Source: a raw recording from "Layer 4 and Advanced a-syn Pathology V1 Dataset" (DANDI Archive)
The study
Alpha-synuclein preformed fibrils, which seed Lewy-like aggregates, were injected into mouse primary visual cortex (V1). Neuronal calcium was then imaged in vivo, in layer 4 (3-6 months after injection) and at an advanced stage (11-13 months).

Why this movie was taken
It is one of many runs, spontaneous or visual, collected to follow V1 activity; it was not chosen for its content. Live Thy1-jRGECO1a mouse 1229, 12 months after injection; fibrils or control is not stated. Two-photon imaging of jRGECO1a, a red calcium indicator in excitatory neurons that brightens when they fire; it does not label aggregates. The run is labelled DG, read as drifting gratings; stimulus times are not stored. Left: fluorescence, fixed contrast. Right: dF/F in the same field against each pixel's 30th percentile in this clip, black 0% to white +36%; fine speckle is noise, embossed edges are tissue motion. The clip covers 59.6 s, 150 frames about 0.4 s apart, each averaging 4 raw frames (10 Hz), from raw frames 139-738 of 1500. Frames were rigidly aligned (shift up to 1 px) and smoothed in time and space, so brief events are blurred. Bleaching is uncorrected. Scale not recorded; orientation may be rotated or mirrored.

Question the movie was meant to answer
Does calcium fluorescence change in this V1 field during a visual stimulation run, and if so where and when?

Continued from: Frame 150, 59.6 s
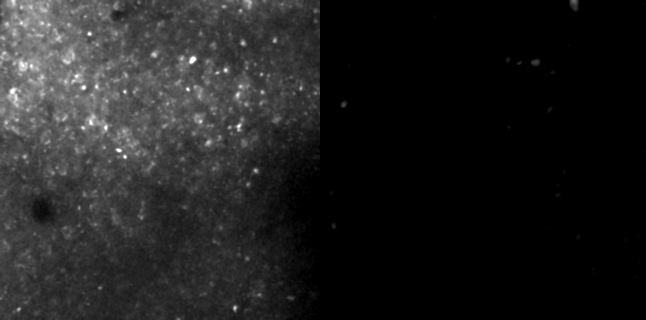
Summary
Excitatory V1 neurons work in two overlapping modes here. Weak input shared across many dendrites and axons probably raises neuropil calcium in irregular waves, while sparse cells fire with their own timing; jRGECO1a reports both. Broad rises crest near 1.6-2.0, 5.6-6.0, 12.0, 14.4, 24.0, 30.0, 34.4, 38.4, 42.0 and 50.4 s, with weaker ones between and after. The wave at 50.4 s is the largest, about 20% above the low before it. Most fade over about 0.4-2 s, as drive eases and pumps and exchangers clear calcium.

Individual cells often outlast these waves or fire between them, and many keep a regular beat. A rounded cell beside the brightest punctum rises about every 4.0 s, strongly at 6.4, 26.4, 30.4, 38.8, 50.8 and 58.8-59.2 s. A pyramidal-shaped neuron keeps no such beat, firing at 16.8-18.8, 30.0, 35.6, 47.2 and 50.0 s.

The abrupt dark spells, including 35.6, 39.2 and 48.8-49.2 s, are mainly not optical: haze drops 7-11% while compact bright puncta, which share any change in light, stay within about 3%. They look black because resting fluorescence declines about 10% by 40 s, as bleaching would give, and falls below the clip's baseline.

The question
Largely yes. Calcium fluorescence changes across the field and in single cells. Broad rises are largest in well-labelled tissue, but the vessel and dim side follow in proportion, probably through scattered light. Active cells are spread through labelled tissue, near the vessel and borders, with fewer toward the dim side.

The timing favours the gratings. Of the 150 most active sites, 46% vary most strongly with a period near 4.0 s, falling mainly into two groups about 1.5-2 s apart, and they keep their phase from the first half of the clip to the second. A second grating run in this mouse shows the same in 43% of sites; a spontaneous run a month later does so in 11%, with no stable phase. In two other mice the whole-field signal beats at 4.0-4.1 s during gratings, but single cells do so weakly or not at all. A 4 s stimulus cycle is therefore probable, though stimulus times are missing. The movie says nothing about pathology.

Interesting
1. The rounded cell returns about every 4.0 s from 3.2 to 59.2 s, but its bursts differ several-fold in height, whether the neuropil is high (38.8, 50.4 s) or falling (26.4 s). Orientation tuning to successive gratings would do this. I am confident of the rhythm, less so of the cause. Align neuropil-corrected traces over all 1500 frames to grating direction.

2. The shared waves are much less regular than the cells. In other mice, V1 neuropil responds reliably to moving gratings and also carries widely coherent, state-dependent fluctuations (PMC5519560), so visual and arousal-linked input may mix here. Confidence is low to moderate. Record pupil, running and stimulus times.

3. A thin process brightens with the pyramidal-shaped soma at 35.2 s. This could be back-propagating spikes or dendritic input. I am moderately sure of the co-activation, but not that the process belongs to this cell. Trace it in a z-stack, then image soma and dendrite faster, with sparse labelling.

